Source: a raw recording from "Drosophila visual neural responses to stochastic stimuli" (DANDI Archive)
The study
The authors altered ion channel expression in single cell types of the fly motion-detection circuit to ask how the timing of excitatory and inhibitory inputs sets speed tuning. T4 (light edges) and T5 (dark edges) are direction-selective neurons.

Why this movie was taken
It is one of many recordings collected to compare T4/T5 responses between manipulated flies and genetic controls. By its label, this female is a control carrying the slo overexpression transgene with no target cell type. Living optic lobe, two-photon imaging (930 nm); T4 and T5 express GCaMP6f, brighter when calcium rises. Left: fluorescence, fixed contrast. Right: dF/F against each pixel's 25th percentile in this clip, black -40.4% to white +642.9%, so mid-dark is no change. The session included sine-wave gratings, but what was shown during this clip, and when, is not stored. Clip 0 to 59.69 s, 195 frames about 0.31 s apart (4 raw frames averaged; assumes 13 Hz, though a header says 3 Hz), from the first 780 of 12762 raw frames. Scale unknown; orientation may be rotated or mirrored. Frames appear motion-corrected, so black margins and jumps can occur; six raw frames were moved back. Stripes or uniform flicker are probably stray stimulus light. Bleaching is uncorrected.

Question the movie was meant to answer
Does calcium in T4 and T5 neurons of this control fly change during the visual session, and if so where and when?

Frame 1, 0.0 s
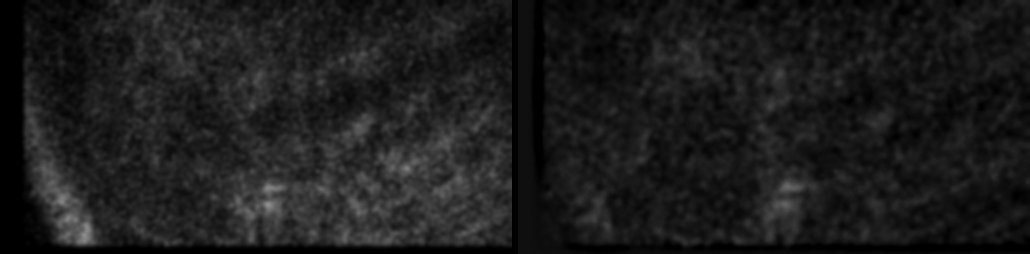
T4 and T5 neurons, the fly's first direction-selective motion detectors, express GCaMP6f here, so their brightness reports calcium. From other work, T4 dendrites in the medulla compare excitatory and inhibitory inputs carrying light-edge signals from neighbouring points in space, T5 dendrites in the lobula do the same for dark edges, and the delays between inputs set preferred direction and speed. Their axons end in four lobula plate layers, one per direction. slo encodes a calcium-activated potassium channel that can shorten depolarisations, so overexpressing it in an input neuron could shift that timing. This control carries the transgene without a target cell type, so its circuit should have roughly normal timing.

At the start most of the labelled neuropil is near its low calcium level: fluorescence is dim and grainy, and dF/F is close to its no-change level. A small cluster of processes low in the middle of the field is the exception, modestly above its own baseline, so some T4/T5 branches may already be active, spontaneously or visually driven. The curved band at the tissue edge is bright in fluorescence but only weakly raised in dF/F, which suggests dense label or background more than strong activity. The faint oblique strands are probably T4/T5 neurites or layered arbors, but one frame cannot assign them.

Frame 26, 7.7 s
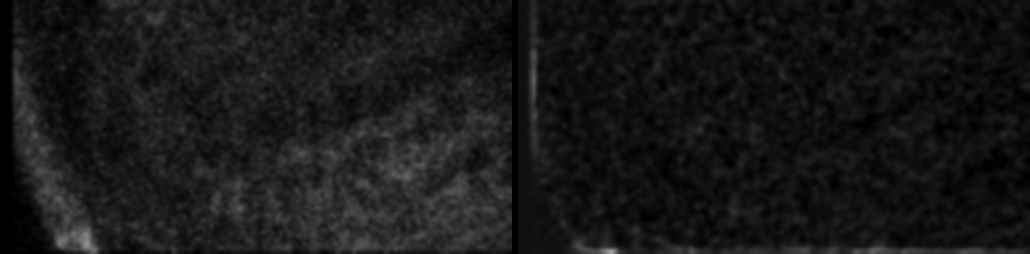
The T4/T5 processes that began above baseline fall back within about 0.6 s, and the labelled neuropil then stays quiet. The mid-field cluster loses most of its dF/F by 0.3 s and is near its later level by 0.6 s, while a separate mid-field spot is raised only at 0.3 s. A dimmer structure persists in fluorescence, probably as resting label. A drop this quick would fit the end of a brief calcium rise: once input stops, calcium is pumped out and unbinds from GCaMP6f over a few hundred milliseconds. The tissue also shifts over the first 2.5 s, so processes moving in or out of focus could explain part of the loss, and my earlier reading of activity in this cluster is less secure.

From 2.5 to 7.7 s no branch or layer shows a sustained rise. The oblique strands stay visible at near-baseline dF/F, so they show where indicator is expressed rather than active cells. Bright lines along the image margins come from displaced edges, not calcium. Whether motion was shown during this lull is unknown.

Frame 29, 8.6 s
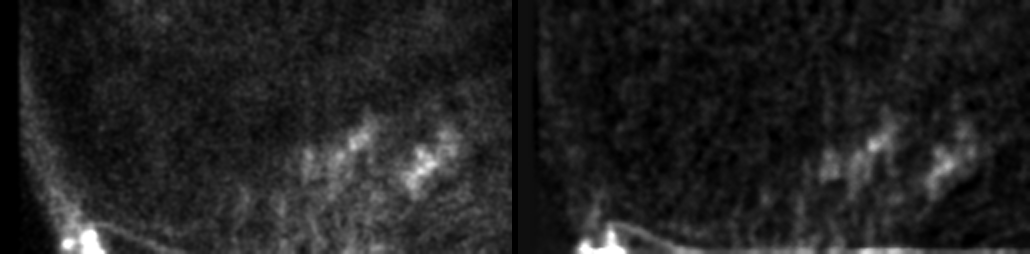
T4/T5 processes now take up calcium in two separate, roughly parallel oblique bands, the first clear response in this clip. The band farther from the curved tissue edge leads, faintly raised at 8.0 s. Both are obvious by 8.3 s and brighter and more beaded at 8.6 s, while the tissue between and above them stays near baseline. The image shifts until about 8.3 s, but the bands keep brightening after it settles, so movement alone is a poor explanation.

The beads are probably clustered axon terminals, and the bands could be two lobula plate layers. If so, only some direction-tuned subtypes are being driven, as a moving pattern would do. Other control flies recorded with the same session type also begin responding at about 8.0 to 8.6 s, which favours a shared visual stimulus over spontaneous or behaviour-linked activity. The climb over roughly 0.6 s is slow for GCaMP6f alone and suggests continuing input or more cells joining.

The base of the tissue edge and a thin strand beside it brighten with the bands. The shift brings some of this into view, but the base keeps brightening after the position settles, so part of its rise is probably calcium too.

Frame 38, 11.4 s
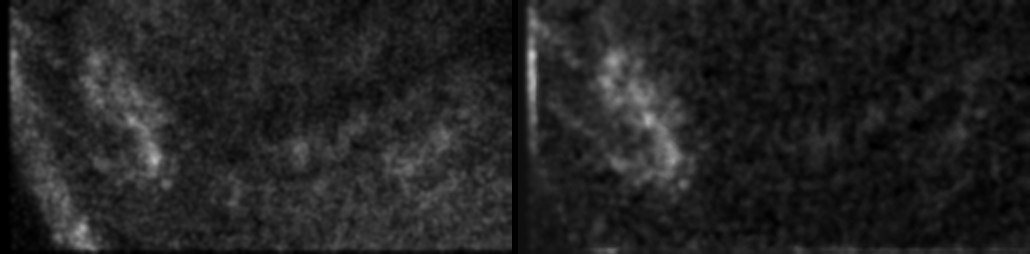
T4/T5 activity moves from one set of processes to another. The two mid-field bands hold their calcium until about 9.5 s, then fall to faint traces by 11.1 s. Before they fade, a compact cluster nearer the curved tissue edge switches on (faint at 9.2 s, clear at 9.5 s), and small patches at the field's upper margin light with it; both then dim too.

A separate elongated band near the tissue edge follows. It is faint at 11.1 s and bright and beaded along its length by 11.4 s, with its lower end close to the earlier cluster. Many neighbouring processes have probably been driven almost together, as when a pattern changes direction or reaches new receptive fields. Its different slant could mark another layer or neuropil, so calling all these bands lobula plate layers would be premature.

The tissue shifts between 10.5 and 11.4 s, so a focus change may add to both the loss and the gain, though the original bands were already fading by 10.5 s.

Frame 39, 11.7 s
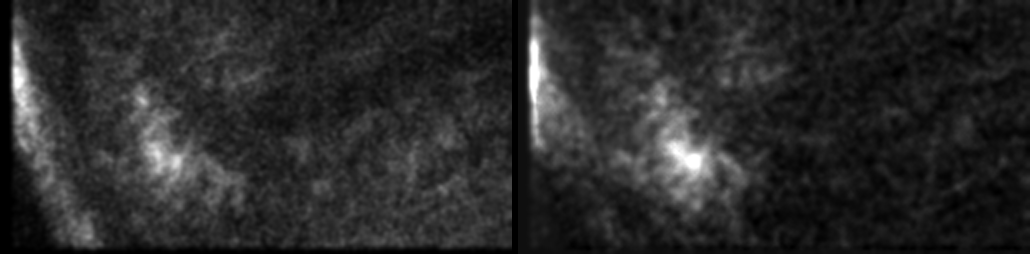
T4/T5 calcium moves on from the elongated band to its lower end and to processes deeper in the field. A compact knot at the lower end climbs to near the top of the dF/F range within about 0.3 s, with weaker signal fanning into neighbouring processes on the side away from the edge. The band's upper half, beaded at 11.4 s, dims to a few spots.

GCaMP6f can rise this fast, so the knot is probably a group of terminals or branches whose receptive fields a moving pattern has just reached. The tissue shifts only slightly here, so movement may sharpen the loss in the upper half but does not explain the knot.

The upper part of the curved tissue edge also brightens two- to threefold in raw fluorescence while its base does not. That local rise is too large for the small shift, so the edge band probably holds T4/T5 processes that are now responding as well. The mid-field bands active at 8.6 s remain near baseline.

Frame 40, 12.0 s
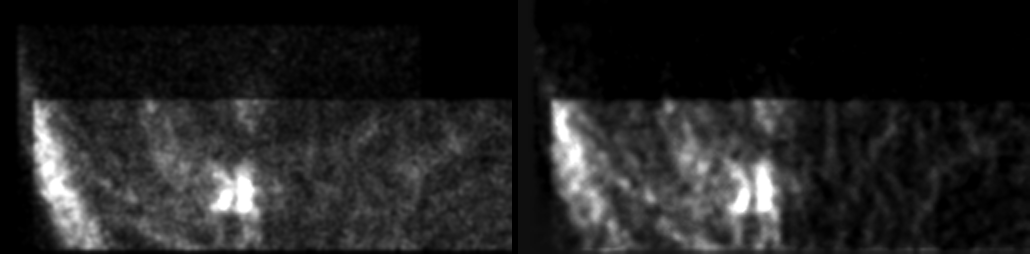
T4/T5 activity moves deeper past the knot, although the image is badly displaced at this step. Two compact, elongated profiles now shine side by side on the deep side of the knot's site, and the knot and its beaded band are reduced to faint patches. The profiles are bright in raw fluorescence too, so they are more than a dF/F effect of bright tissue landing on pixels with a dim baseline.

Much of the upper field is blank or dim, meaning the averaged raw frames do not all cover the same tissue. The fly may have moved, or the strong local signal may have misled the frame alignment; nothing here separates these. The doubled shape is therefore unreliable, since one structure averaged at two positions would look like this.

The middle and lower parts of the tissue edge now brighten about three- to fourfold over rest, after its upper part did so at 11.7 s. The rise therefore runs along the edge band, as a pattern crossing a retinotopic layer would produce. In other control flies activity is also moving deeper from the edge side at about this time.

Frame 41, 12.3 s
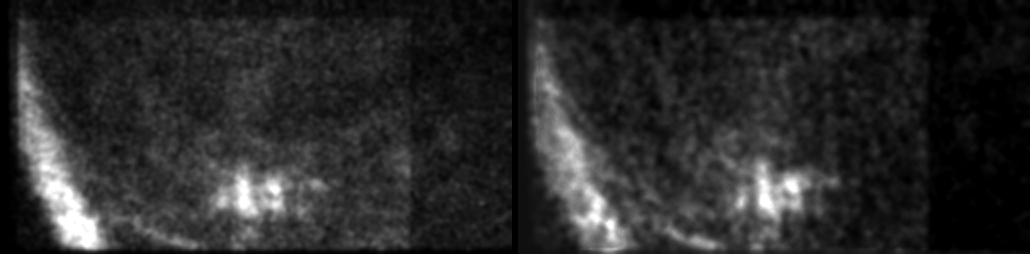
T4/T5 activity continues to spread away from the curved tissue edge. One of the two elongated profiles remains bright, its neighbour on the edge side fades to a small spot, and a new compact patch with a weak lateral extension appears on the far side. Terminals nearer the edge are probably losing their drive as those deeper gain it.

A dim margin far from the edge shows that the averaged raw frames still do not overlap fully, so the exact outlines, and whether the pair is partly a displaced copy, remain uncertain.

The base of the tissue edge reaches its brightest, while its upper part has already dimmed. A rise that travels along the edge band from the upper part to the base in about 0.6 s supports activity there too. A thin process beside the base brightens with it.

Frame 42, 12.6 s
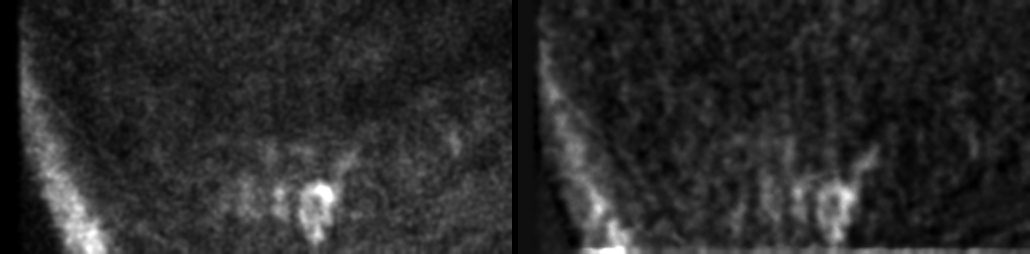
T4/T5 activity reaches deeper processes while those behind it fade. The central profile is now only faint streaks, and a ring with a dim centre and a thin oblique process shines farther from the edge. Image coverage is nearly complete again. The tissue edge is displaced by only about 2% of the field width relative to 11.4 s, much less than the advance of the bright signal, so movement cannot account for the progression. A small depth change may still alter shapes.

The far-side patch of the previous step already enclosed a small dark gap, so the ring may be the same group at full response. A hollow profile with a process could be a cell body, because GCaMP6f is largely kept out of the nucleus, but terminals around an unlabelled gap fit as well.

The upper tissue edge is back near rest and only the base remains bright, so calcium there is clearing in the order in which it rose.

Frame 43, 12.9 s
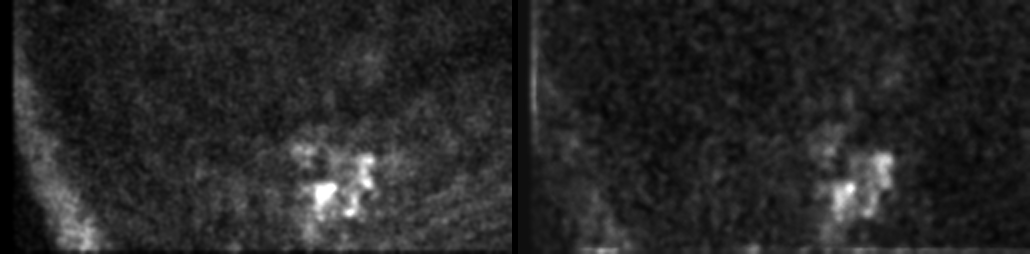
T4/T5 activity advances again, and a bright cluster deeper in the field replaces the ring within one step. A compact lobe, a knobbly chain on its far side from the tissue edge and a dimmer patch above are now active. Activity has moved steadily deeper since 11.4 s, covering about two fifths of the field's width. Over the last step the curved edge moves slightly outward while the cluster lies farther in, so a sideways slide does not explain the change.

The lumpy chain looks more like clustered terminals or varicosities than one soma, which weakens my cell-body suggestion for the ring. The lobe and chain are bright in raw fluorescence as well as dF/F, as active terminals would be. If these processes are retinotopic, a pattern crossing visual space would drive them one after another, and calcium need not pass between cells. The edge band is fading, and neuropil that has not been reached, or was passed earlier, stays near baseline.

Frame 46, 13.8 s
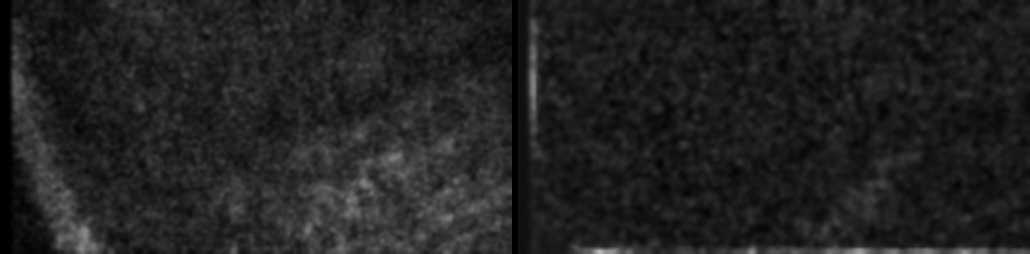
The edge-to-deep succession ends at the knobbly chain, whose T4/T5 terminals then clear their calcium in place. The lobe nearer the tissue edge drops out first, by 13.2 s. The chain keeps its hooked shape and side branch as it dims at 13.5 s and falls almost to baseline by 13.8 s, with the curved edge nearly still. Dim raw fluorescence remains along the same path, so the processes are probably still in the plane with only resting indicator signal; a small focus drift could add to the loss.

Decay over roughly half a second fits drive ending, followed by calcium extrusion and unbinding from GCaMP6f. The separate patch above peaks at 13.2 s and fades by 13.8 s, so nearby groups were not fully synchronous, perhaps because their receptive fields or preferred directions differ. The fade in place makes dense label drifting through focus an unlikely source of the chain's brightness.

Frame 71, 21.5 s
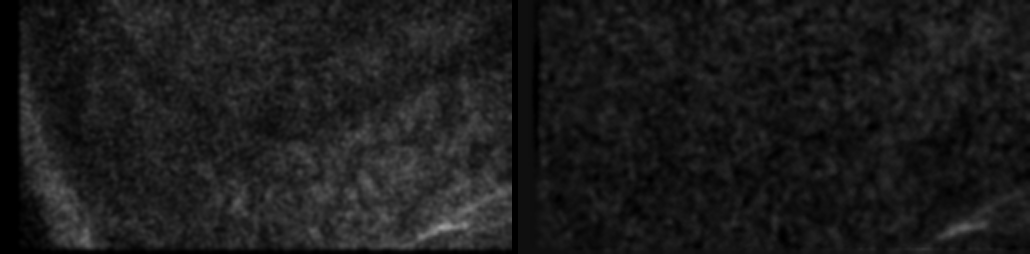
T4/T5 activity returns weakly in brief local episodes separated by lulls. A thin oblique band deep in the field, far from the curved tissue edge, brightens from 14.2 s, is strongest at 14.8 to 15.1 s and fades by about 15.7 s. The chain that cleared at 13.8 s is modestly raised near the end of this, at 15.1 s, and again at 16.6 s together with a faint patch above, each time for one or two frames. The labelled neuropil then stays quiet from about 17 to 20 s. Several fine, roughly parallel strands reappear near the band's site at 20.3 s; one is brightest at 20.6 s and still raised at 21.5 s, while the mid-field cluster stays near baseline.

The later episode therefore involves fewer processes, perhaps because a different direction or part of visual space is driven, if this is visual. The strands could be bundled neurites or a thin terminal layer. The curved edge moves only slightly, which favours calcium, but such fine structures near the image margin could also drift into focus. A recurrence alone does not establish stimulus locking.

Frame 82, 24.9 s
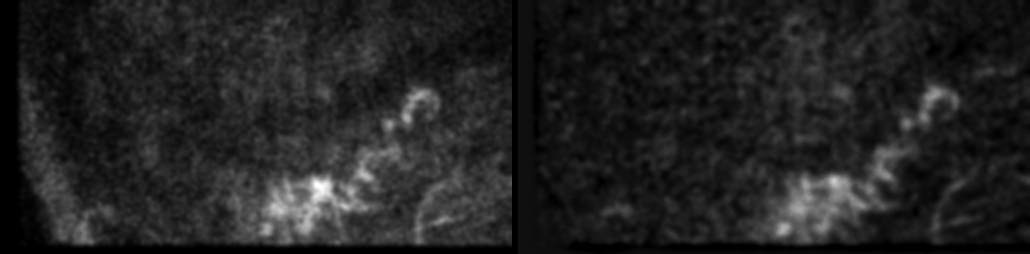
T4/T5 calcium now rises in a succession of neighbouring groups, starting beside the curved tissue edge and ending deep in the field. The oblique strand fades by 22.2 s and the neuropil is quiet at 22.8 s. A thin band near the edge appears at 23.4 s and becomes intensely beaded at 23.7 s, with a weaker patch deeper in that takes over by 24.0 s. By 24.3 s the band has dimmed and mid-field clusters are active; by 24.9 s those have faded in turn, and a broad lumpy cluster is bright, with a knobbly chain leading from it to a hook deeper still.

The edge stays nearly in place, so movement poorly explains this order. T4/T5 terminals are retinotopic in other work, so a pattern crossing visual space probably drives them successively; calcium need not spread between cells. The edge band itself rises weakly and in the same order, its upper part at 24.0 s and its base by 24.6 s.

The same edge-to-deep order ran from 11.1 to 13.2 s, about 12 s earlier, through many of the same places. Other control flies show sweeps at nearly these two times, which favours a recurring stimulus, although its timing is not stored.

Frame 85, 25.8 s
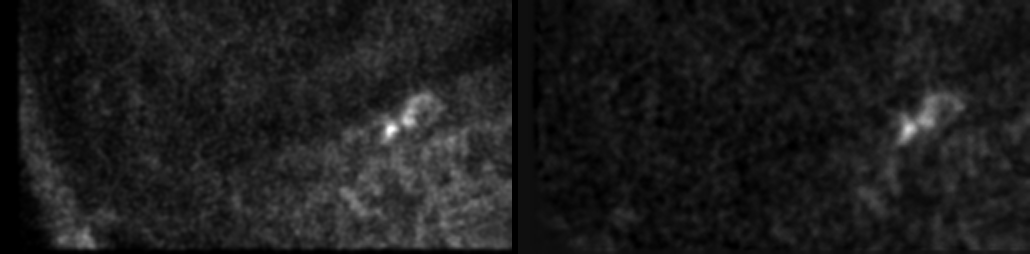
T4/T5 activity narrows to the deep hook beyond the chain, continuing the progression away from the curved tissue edge. The broad cluster weakens by 25.2 s, is only a faint arc by 25.5 s and is near baseline by 25.8 s. The chain's middle fades with it, yet the two beads at the base of the hook brighten from 25.5 s. Bleaching or a general loss of signal would not spare and brighten these neighbours, so drive has probably ended for the cluster's terminals while it continues or strengthens in the beads.

The cluster-before-chain order matches 12.9 to 13.8 s, again about 12 s earlier, which strengthens the case for a recurring stimulus. That earlier sweep ended at the chain without lighting the hook, so this one reached farther or drove other cells.

A focus change probably adds to the cluster's fast loss: textured neuropil below the hook brightens diffusely in raw fluorescence with little dF/F gain, and a thin curved process there disappears. The tissue edge stays nearly in place, which does not exclude a depth shift.

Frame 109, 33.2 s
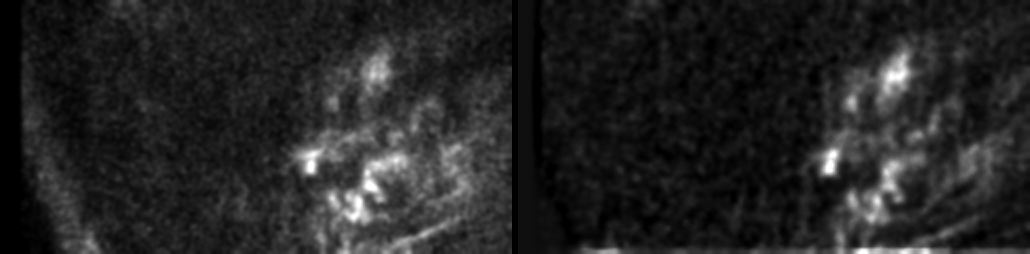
T4/T5 neurons go quiet for several seconds, then neighbouring groups respond in order from deep in the field toward the curved edge, giving one of the broadest responses so far. The hook has lost its calcium by 27.1 s, when only a faint deep patch and a small spot at the base of the tissue edge are raised. The neuropil then stays near baseline from 28.3 to 32.0 s. A deep cluster switches on first at 32.3 s. By 32.6 s it and the hook form a bright loop; by 32.9 s an upper cluster joins; and by 33.2 s, as the deep cluster and hook dim, a compact knot nearer the edge, the branched chain and fine oblique strands are bright, while tissue close to the edge stays near baseline.

This order is opposite to that at 23.4 to 25.8 s, so a pattern may be crossing visual space the other way, with each group answering as it enters its receptive fields. Weaker strands appeared near 20.6 s and the mid-field bands began at 8.0 s, so a spacing of roughly 12 s again suggests a recurring stimulus. Other control flies also become active here, at about 32 to 34 s.

The edge shifts slightly, so movement may alter which processes are in view, but the widespread rise in raw fluorescence favours calcium. The bright lower margin is displacement.

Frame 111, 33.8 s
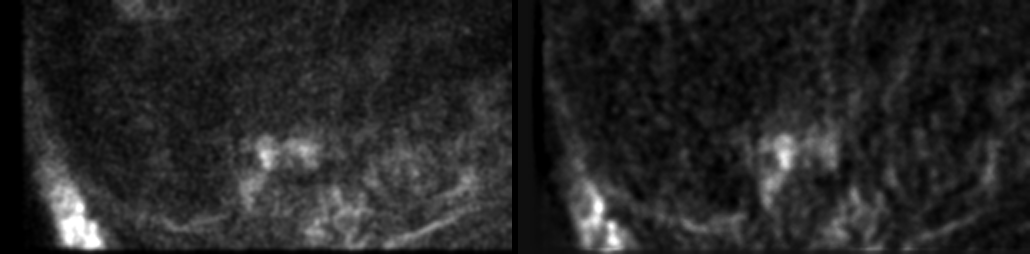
T4/T5 activity sweeps onward from deep groups toward the curved tissue edge over about 0.6 s, with each group losing calcium as the next gains it. By 33.5 s the upper cluster is fading, while the compact knot has widened on its edge-facing side into a ring-like group of terminals, with two weak spots beyond it. By 33.8 s the ring is dim and those spots have become the bright lobe and its tail. The lower cluster also broadens edgeward, then weakens.

The branched chain dims in place from 33.2 to 33.5 s, so a sideways slide poorly explains the first step. This order is opposite to that at 23.4 to 24.9 s, so if terminals are retinotopic here, a pattern may be crossing visual space the other way; successive receptive fields would suffice, without calcium spreading between cells.

The base of the edge and a thin curved process beside it brighten abruptly at 33.8 s, the base by more than twofold in raw fluorescence, while the edge moves little. The edge band probably responds too, this time at its base first, whereas at 11.7 to 12.3 s its base came last. A small position shift may contribute.

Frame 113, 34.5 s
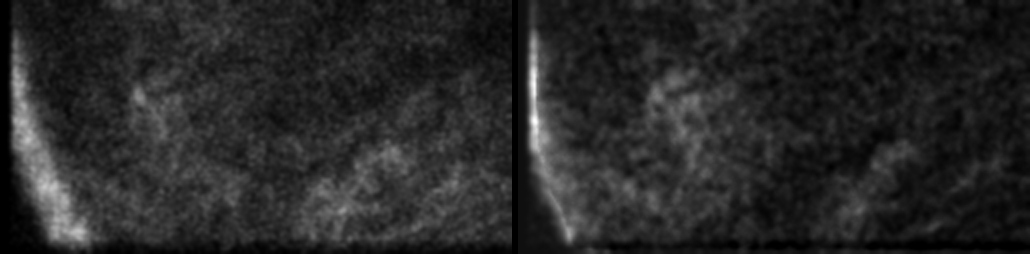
The T4/T5 response continues toward the curved tissue edge and along the edge itself. By 34.2 s the bright lobe and its tail have lost most of their calcium signal, in raw fluorescence as well as dF/F, while a fainter patch appears on the lobe's edge-facing side. That fits drive ending for one group of terminals as neighbours are recruited, extending the sweep of the previous steps. By 34.5 s a diffuse patch nearer the edge remains.

The lower part of the edge band is brightest at 34.2 s and its middle at 34.5 s as the base fades, so its response travels from base to upper part, opposite to the order at 11.7 to 12.3 s.

The tissue moves outward by about 2 to 3% of the field width between 34.2 and 34.5 s, and the thin curved process vanishes, so depth may also change. The patch lies much farther from the lobe's site than that shift, which favours recruitment. The thin line at the outer border of the edge is partly this displacement, onto pixels with a dim baseline.

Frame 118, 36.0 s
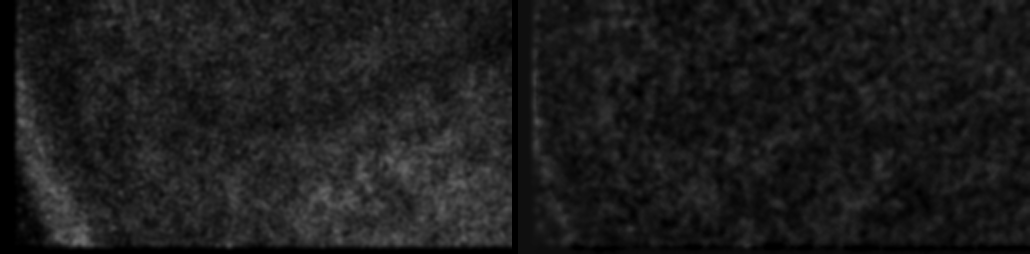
T4/T5 activity reaches a beaded band near the curved tissue edge, completing the deep-to-edge sweep, and then the response fades. By 34.8 s this band is bright along its length, with a knot at its lower end, and the upper part of the edge band peaks with it. The deep knobbly chain, which dimmed after 33.2 s, is raised again at the same time. The band turns diffuse at 35.1 s while the knot persists, and both are nearly gone by 35.4 s. The chain outlasts them, faintly visible at 35.7 s and at baseline by 36.0 s.

The band resembles those at 11.4 and 23.7 s, but here it comes last rather than first. That supports a recurring stimulus that can cross visual space in opposite directions, although its timing is not stored. The chain's second rise does not fit a single pass and suggests renewed drive to the same cells, perhaps from another feature of the pattern.

Deep neuropil keeps its resting fluorescence at 36.0 s, so ending drive and calcium clearance best explain the quiet.

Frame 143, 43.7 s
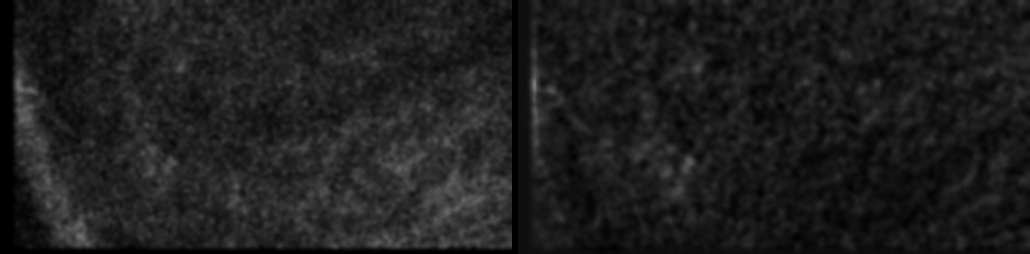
The deep T4/T5 chain fires once more before the circuit goes quiet. It switches on at 36.6 s, peaks at 36.9 s in both raw fluorescence and dF/F, with a patch above it and the tissue edge nearly in place, and is weaker by 37.2 s. A faint remnant of both persists at 37.5 s and is almost gone by 37.8 s, which fits renewed brief drive followed by calcium clearance. The same chain was active near 13.2 and 25.2 s, so this extends the roughly 12 s recurrence.

The neuropil stays near baseline through 40.0 s. A loose cluster between the curved edge and mid-field is then weakly raised from about 41 s to 43.7 s. It may be receiving low, sustained drive, but the upper edge shifts outward and faint oblique strands reappear deep in the field over the same period, so a change of depth probably contributes. I would not count it as a firm response.

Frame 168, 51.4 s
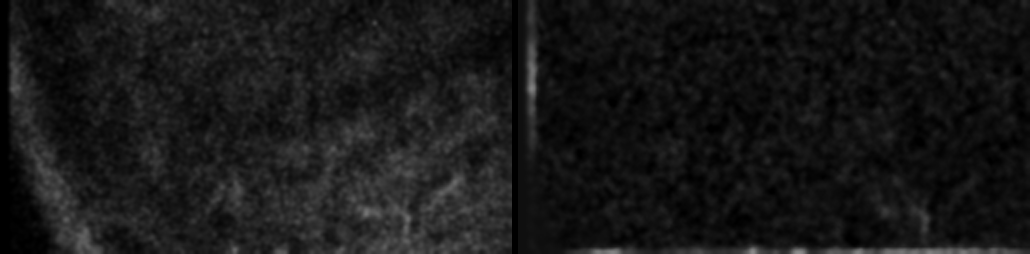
T4/T5 neurons respond again after the lull, with deep and mid-field processes active before groups nearer the curved tissue edge. The neuropil is near baseline at 44.9 s; a mid-field band and a deeper oblique band rise at 45.5 s and are bright by 45.8 s. At 46.2 s the mid-field signal is concentrated on the edge-facing side, and by 46.5 s it has faded while the deeper band remains raised. By 46.8 s a branching process and a patch nearer the edge have switched on, followed by a short upper process close to the edge at 47.4 s. These fade by 48.9 s and are almost gone by 50.2 s.

The bands lie where those at 8.6 s did, but the order follows the deep-to-edge sweep at 32.3 to 34.8 s about 13 s earlier. Other control flies sweep in this direction at 45.5 to 47.5 s, so a shared, recurring visual stimulus is likely, though its timing is not stored. The deeper band's longer response suggests that some cells receive sustained drive outside the sweep.

Spots at the base of the edge outlast the sweep, rising from about 46.8 s and fading by 50 s. The thin forked process deep in the field at 51.4 s is only slightly raised and may have drifted into focus.

